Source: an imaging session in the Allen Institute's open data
# Seven inputs to a visual cortex neuron, and only one clearly follows the movie

A neuron in primary visual cortex might be expected to receive a steady report of what the eyes see. The dendrites in this session received something more mixed. Seven spots on them flashed with glutamate, the transmitter of excitatory synapses, while a mouse watched the same movie twice. One spot clearly repeated part of its pattern, two did so faintly, and four did not do so measurably. Glutamate summed over whole branches showed no detectable trace of the movie's sequence, yet it rose when the mouse shifted its weight.

Two further things were unexpected. Red light, collected for a voltage sensor, did repeat faintly with the movie, though it may only be stray light from the screen. And slow waves of brightness, probably made by blood vessels, rose and fell for eight minutes and then almost stopped.

## The cell and the experiment

Neurons in the upper layers of visual cortex collect thousands of excitatory synapses. Some come from layer 4, the main recipient of visual signals from the thalamus. Others come from neighbouring cells and from distant areas. Each synapse releases glutamate on only some of the occasions when its axon fires. The receiving cell adds these unreliable messages together, along with inhibition, to set its own voltage.

The mouse was a four-month-old wild-type male, head-fixed on a wheel, with no task. It saw 30 seconds of grey screen, two back-to-back showings of a five-minute movie of shifting black and white stripes called zebra noise, and grey again. The recording lasted a little over eleven minutes. Screen times are known to about 25 ms, and wheel movements lined up with movements of the brain to within about 50 ms throughout.

A fast two-photon microscope followed six stretches of dendrite, about 220 µm in all, at depths of 113 and 133 µm. The experimenters assigned them to one neuron whose cell body lay at the shallower depth, around the top of layer 2/3. Its type was not recorded, and no trace from its cell body was available.

The session was a trial of two sensors. The green one, iGluSnFR4f, brightens when glutamate reaches the outside of the cell, so it reports input. The red one, VADER, is meant to report membrane voltage. Its published version, targeted to cell bodies in mice, brightens with depolarisation and responds well to spikes but weakly to smaller changes (bioRxiv preprint, 2026, PMC13251918). Below, a "site" is a spot about a micrometre wide with its own glutamate signal, presumably one synapse or a few. "Whole branches" means all the light from the imaged strips, including the tissue beside each dendrite.

## Single inputs

### 1. Glutamate arrives in brief flashes, with or without the movie

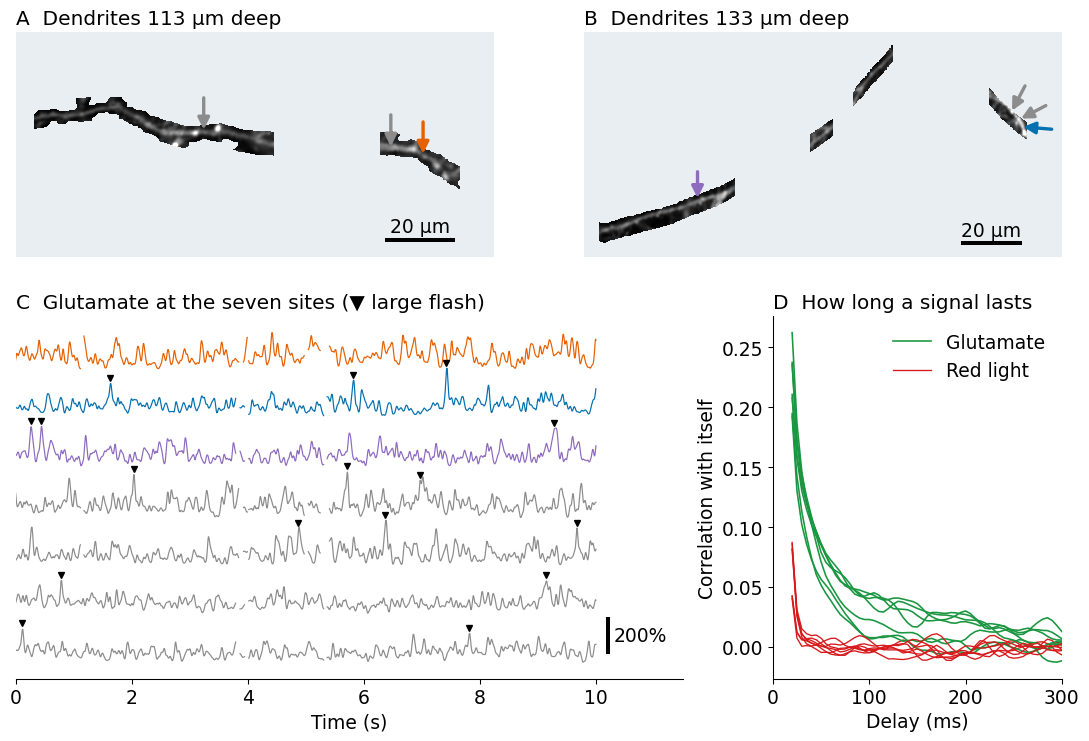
Seven sites stood out, three at the shallower depth and four at the deeper one (arrows in A and B). The three coloured sites are those that followed the movie. All seven lay on or very close to the dendritic shaft. One site per 30 µm is far below the usual density of synapses, so these are only the most conspicuous inputs.

Each site produced 9 to 16 large flashes a minute, counting only those five standard deviations above the noise (C). Noise alone would supply about 7% of that count. With smaller flashes included and the expected false ones subtracted, the rate was 0.5 to 0.8 per second. This is still a lower limit, because the sites were dim and about half of each one's variance over tenths of a second was photon noise.

The signals behaved like transmitter release. They rose faster than they fell, clearly so at six sites and weakly at the seventh. Their main component faded with a time constant of about 25 ms, while red light from the same spots had almost no such persistence (D). That matches the 26 ms decay measured for this sensor after single action potentials in mouse visual cortex (Aggarwal and colleagues, Nature Methods, 2025). A smaller component lasted about 180 ms, which probably reflects short spells of faster firing in the axons.

The movie did not make large flashes more common. A site averaged 12.6 a minute during the movie and 13.1 during grey, although there were only about 80 seconds of grey for comparison. The likely reason is that cortical axons keep firing without a patterned stimulus, so that a movie can rearrange their activity without adding much to it.

### 2. One site clearly follows the movie, and two faintly

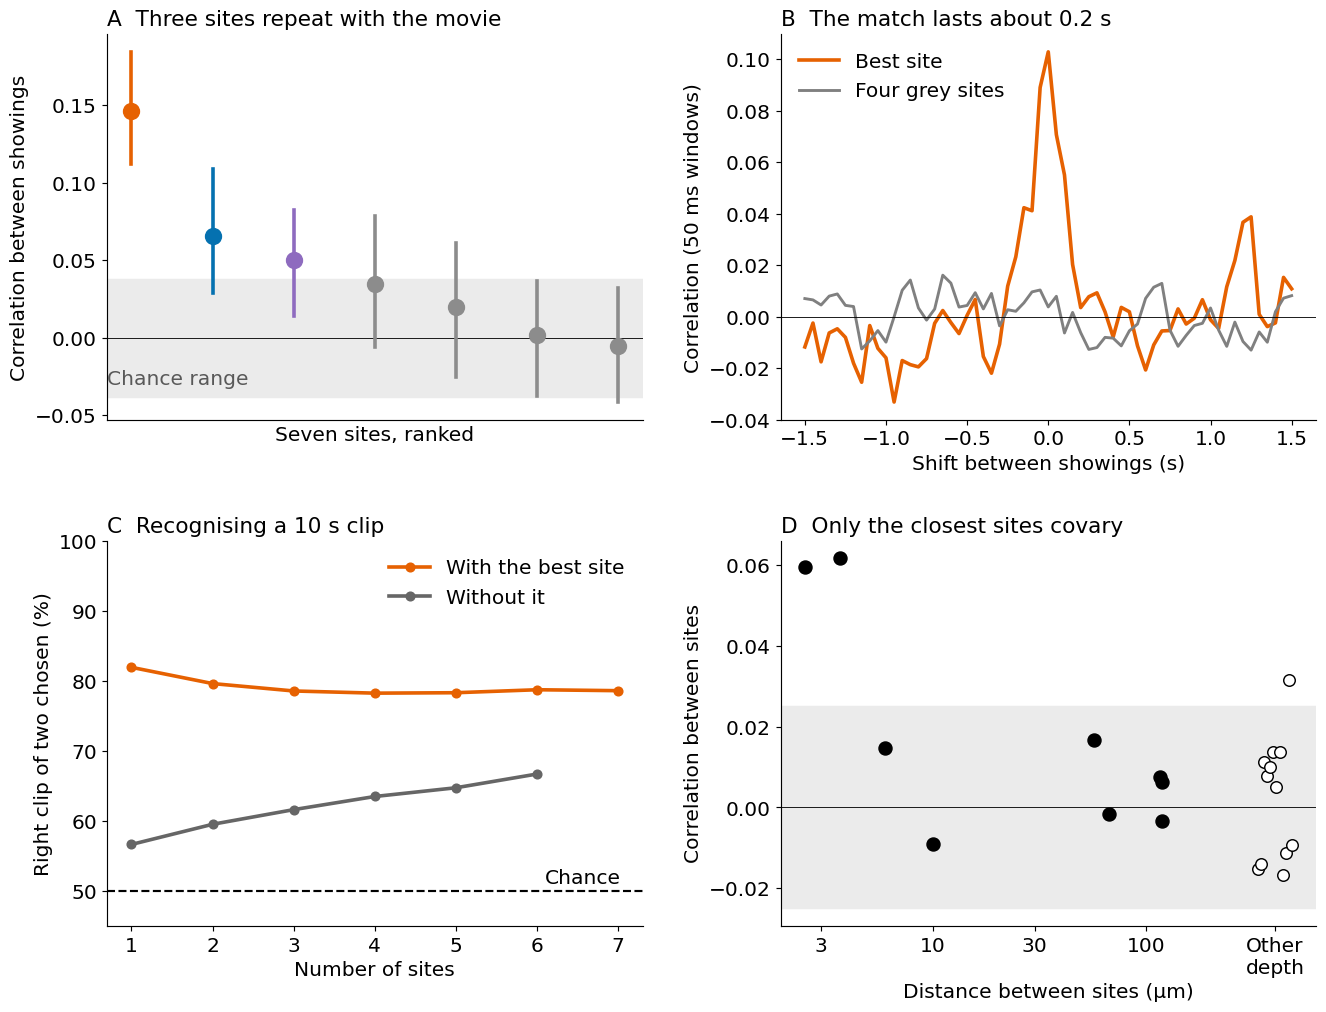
An input driven by the movie should rise and fall at the same points in both showings. The best site did, with a correlation of 0.15 between showings over 100 ms windows (95% interval 0.11 to 0.18). Sliding one showing against the other gave chance values within about ±0.04 (A). Two more sites reached 0.07 and 0.05. All three passed a test that allows for having examined seven, but the third is marginal and failed with 50 ms windows. The remaining four ranged from about zero to 0.035.

These values are small partly because of photon noise. After allowing for it, roughly a quarter of the best site's fluctuation was tied to the movie. Its match between showings peaked at zero shift and was about 200 ms wide at half height (B). That is far longer than one flash, so the movie seems to set periods in which release is more likely.

The best site followed the movie throughout, with a correlation between 0.10 and 0.20 in every minute. The second site was less steady, at 0.09 in the first half and 0.04 in the second. Removing the effects of wheel movement and brain motion left all three values essentially unchanged. The best site still repeated, at 0.10, over the moments when the mouse was still in both showings.

Individual large flashes, however, seldom recurred. Of 417 across all sites in the first showing, 15 recurred within 100 ms of the same point in the second, where chance predicts 17. Even at the best site only 1 of 65 recurred, though so few events could not reveal a modest excess. That site's large flashes did favour certain parts of the movie. Over both showings, 64 fell in the third of moments when it was most active in the other showing, and only 32 in the third when it was least active.

Variable firing and chancy release would produce this pattern: the stimulus tilts the odds, and any one large event is mostly luck. Unmeasured eye movements could also have lowered the match. The four sites that did not repeat may be visual inputs that prefer features this movie lacked.

### 3. The best site tells as much about the movie as all seven

Ten seconds of the best site's activity in one showing were enough to pick the matching clip from two candidates in the other showing 82% of the time (C). Chance is 50%, and 95% of misaligned comparisons stayed below 58%. Among all thirty clips it picked the right one 32% of the time, against 3% by chance. With two-second clips the two-way score fell to 64%, and with thirty-second clips it rose to 93%.

More inputs helped little or not at all when they were weighted equally. All seven together scored 79%, and the six without the best site scored 67%. The best two together reached 84%. The same site ranked first in each half of the movie separately, so its lead is not an accident of selection.

Information about this movie was therefore spread very unevenly. A plausible explanation is that one axon had a receptive field well suited to the stripes, and that the others added mainly unrelated activity. Glutamate on the outside of a dendrite does not reveal the strength of a synapse, so it is unknown whether the neuron gives this input any special weight.

### 4. Inputs are nearly independent beyond a few micrometres

Of the 21 pairs of sites, only two clearly fluctuated together (D). They were the two closest pairs, 2.5 and 3.7 µm apart on one branch, and each had a correlation of 0.06. A pair 6 µm apart gave 0.015. The best movie site and its neighbour 10 µm along the same dendrite gave −0.01. The 19 pairs other than the closest two averaged 0.003, and sites at different depths were no more alike than that. Photon noise roughly halves all these values.

Even the close neighbours were separate sources. When one produced a large flash, the other rose by at most about 4% as much. They were therefore not one synapse seen twice.

Neighbouring synapses are known from other work to have correlated activity (summarised in Nature Communications, 2021, PMC8239006), and this could be a weak example. But both pairs share a site, and their red light was also slightly correlated, at 0.02. A little glutamate spilling between sites, or shared background light, would explain the result equally well. The firmer conclusion is that sites on a short stretch of dendrite mostly flash separately, probably because different axons serve them.

## Whole branches

### 5. Small body movements bring extra glutamate

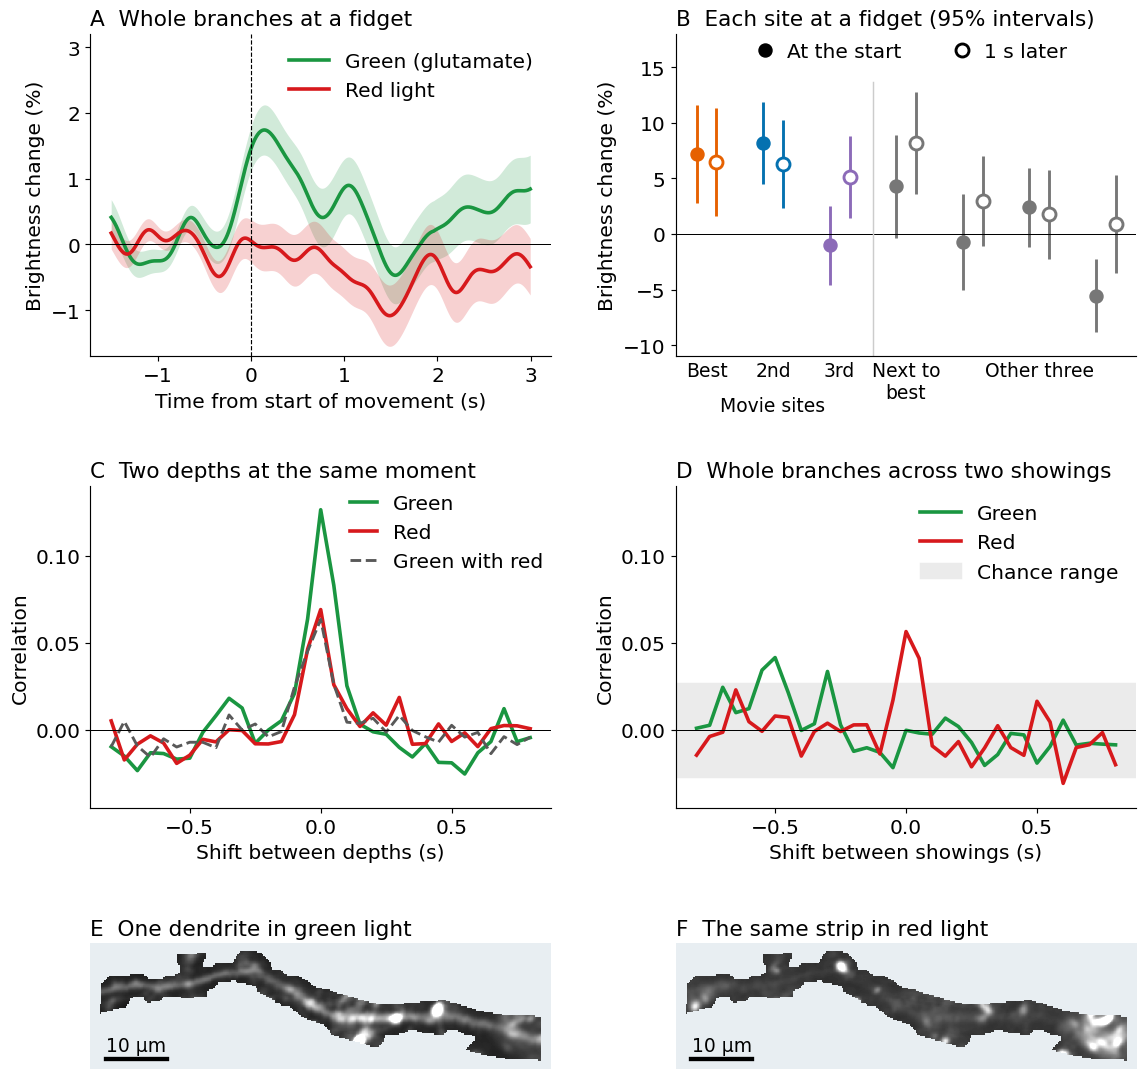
The mouse never ran. Its wheel advanced only about one turn in the whole session. It did fidget, rocking the wheel for 13% of the time, and about a hundred of these movements began after at least 1.5 seconds of quiet.

In the 0.6 seconds around the start of a fidget, green light from the whole branches rose by 1.6%, which is 4.5 standard deviations beyond the value at arbitrary times (A). It rose at both depths, by about 1% and 2%. Red light did not rise (−0.1%).

The sites differed (B). The two best movie sites rose by 7 to 8% at the start of a fidget. The best site's neighbour, which did not measurably follow the movie, rose by 4% and reached 8% a second later. With fainter fidgets included, its early rise was as large as theirs. The third movie site rose only late, by 5%, and the other three showed no clear rise. Together the seven sites distinguished a second with movement from a second without it 67% of the time on held-out data, where 50% is chance.

Fidgets also displace the brain, here typically by about 0.3 µm sideways, and this can imitate a response. One site's apparent 5% drop and a late 1% dip in red light both shrank greatly once displacement was accounted for, and they were probably artefacts. The main increases survived, at 1.9% for the branches and about 6% for the three most responsive sites.

Spontaneous movement is known to modulate visual cortex in mice, though it does so very little in monkeys (Talluri and colleagues, Nature Neuroscience, 2023). Here that influence is already present in the glutamate arriving at a cell. It can share a site with a visual signal, or appear at a site with no measurable one. The axons may come from neurons that fire more when the animal stirs. Alternatively, the eyes may move with each fidget and sweep the image across the retina, but eye position was not available to test this.

### 6. The movie is undetectable in summed glutamate, but shows faintly in red light

Branches at the two depths shared fast fluctuations in green light during the movie, with a correlation of 0.13 over 50 ms windows (C). The sharing was nearly as strong while the mouse was still, and it survived removal of brain motion. It was not locked to the movie. Summed green light correlated between showings at just 0.002, with a chance range of about ±0.03 (D).

Inputs with different preferences may peak at different moments, so that their movie responses flatten out in the sum. Dilution also matters. The seven sites supplied only a few per cent of the green light, and a repeating signal below about 0.7% of its brightness would have been missed. The shared fluctuations could be ongoing swings in local network activity. Part of them may be optical, since green at one depth also correlated with red at the other, at 0.06.

The summed red light did repeat. Its correlation between showings was 0.055, about four standard deviations above chance. The effect appeared at both depths and in both halves of the movie. The repeating part amounted to about 1.3% of the red brightness, and its match was only about 100 ms wide. Green light leaking into the red detector cannot explain it, because the summed green light had no such repeating part to leak.

Little of this red light seems to have come from the dendrites. They were about three times as bright as their surroundings in green, but only about 1.4 times in red (E and F). Most of the red came from diffuse background and scattered bright blobs. It also did not rise when fidgets brought more glutamate.

The repeat is therefore poor evidence of this neuron's voltage. Stray light from the screen would repeat exactly, and it is the simpler explanation. The red light did not follow a timing patch that flickered on the screen, but a small patch is a weak test. A voltage signal from this or surrounding cells remains possible, and is only a guess.

### 7. Slow waves of brightness fade after eight minutes

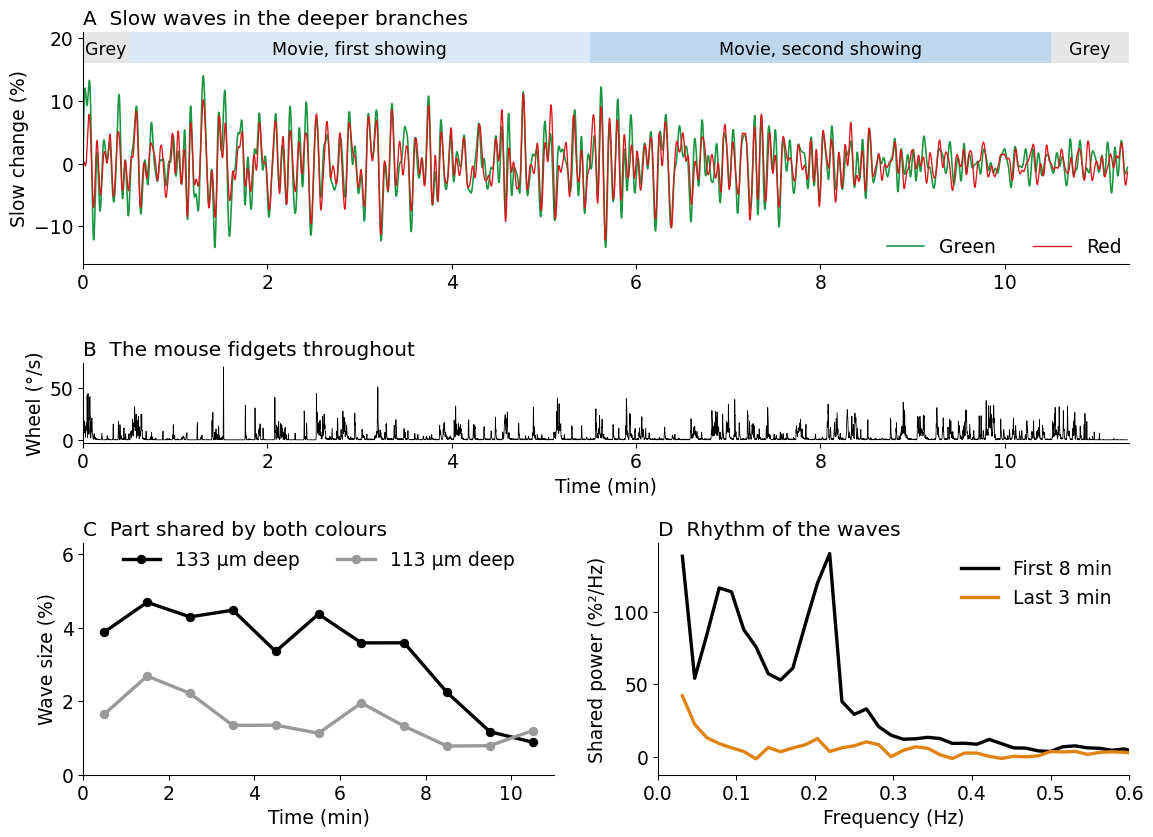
The largest slow change in the branches was probably not neuronal. For the first eight minutes the deeper dendrites brightened and dimmed by up to about 10%, with irregular cycles near 5 and 12 seconds (A and D). Green and red moved together without a measurable delay, with a correlation of 0.88. The part shared by the two colours had a standard deviation of 4.1% in the deeper branches and 1.8% in the shallower ones. The two depths rose and fell in step (0.71).

Then, over about two minutes, the waves subsided (C). In the last three minutes their size was 1.3% in the deeper branches, a tenfold fall in power, and 0.9% in the shallower ones. The movie was still playing when they faded. The same closing stretch of it came with waves of 3.6% in the first showing and 1.4% in the second, and the waves did not repeat between showings.

The tissue had not gone dark or silent. Mean brightness stayed within 5% of its earlier level, and large glutamate flashes continued at about 13 a minute per site, against 12 before. The brain had crept about 2 µm sideways, but its back-and-forth motion was about as large as before and predicted at most 11% of the waves' variance. The timing of fidgets predicted none of it. A wavering laser should have affected all branches about equally, yet even at one depth the waves were about twice as large on one branch as on another.

Vasomotion, the rhythmic narrowing and widening of small arteries, is the likeliest cause. In awake mice it occupies this frequency range, and comes and goes in spells averaging about a minute and a half (Neurophotonics, 2025, PMC12361817). Blood absorbs light, and changes in vessels can alter two-photon signals by as much as activity sensors do, even in cells carrying an inert fluorescent protein (Yogesh and colleagues, eLife, 2025). Branches lying under different vessels would be shaded by different amounts. No vessel was measured here, so this is an inference.

Why the waves faded is unknown. A long spell of vasomotion may simply have ended. Slow swings in blood volume also depend on arousal and grow markedly when head-fixed mice fall asleep (Turner and colleagues, eLife, 2020). This mouse moved somewhat more at the end, 17% of the time against 12% earlier, so it may have become more alert. But it fidgeted throughout (B), and the change happened only once.

## How far this reaches

These are seven conspicuous sites on what is taken to be one neuron, in one mouse, with two showings of one movie. Three of seven is not an estimate of how many cortical synapses are visual, and the movie's frames were not available to show which features the sites preferred. Within those limits, the session shows neighbouring inputs acting almost independently and differing greatly in how well they follow a stimulus. It also shows that the clearest visual input here varied widely from one showing to the next and rose when the animal moved.

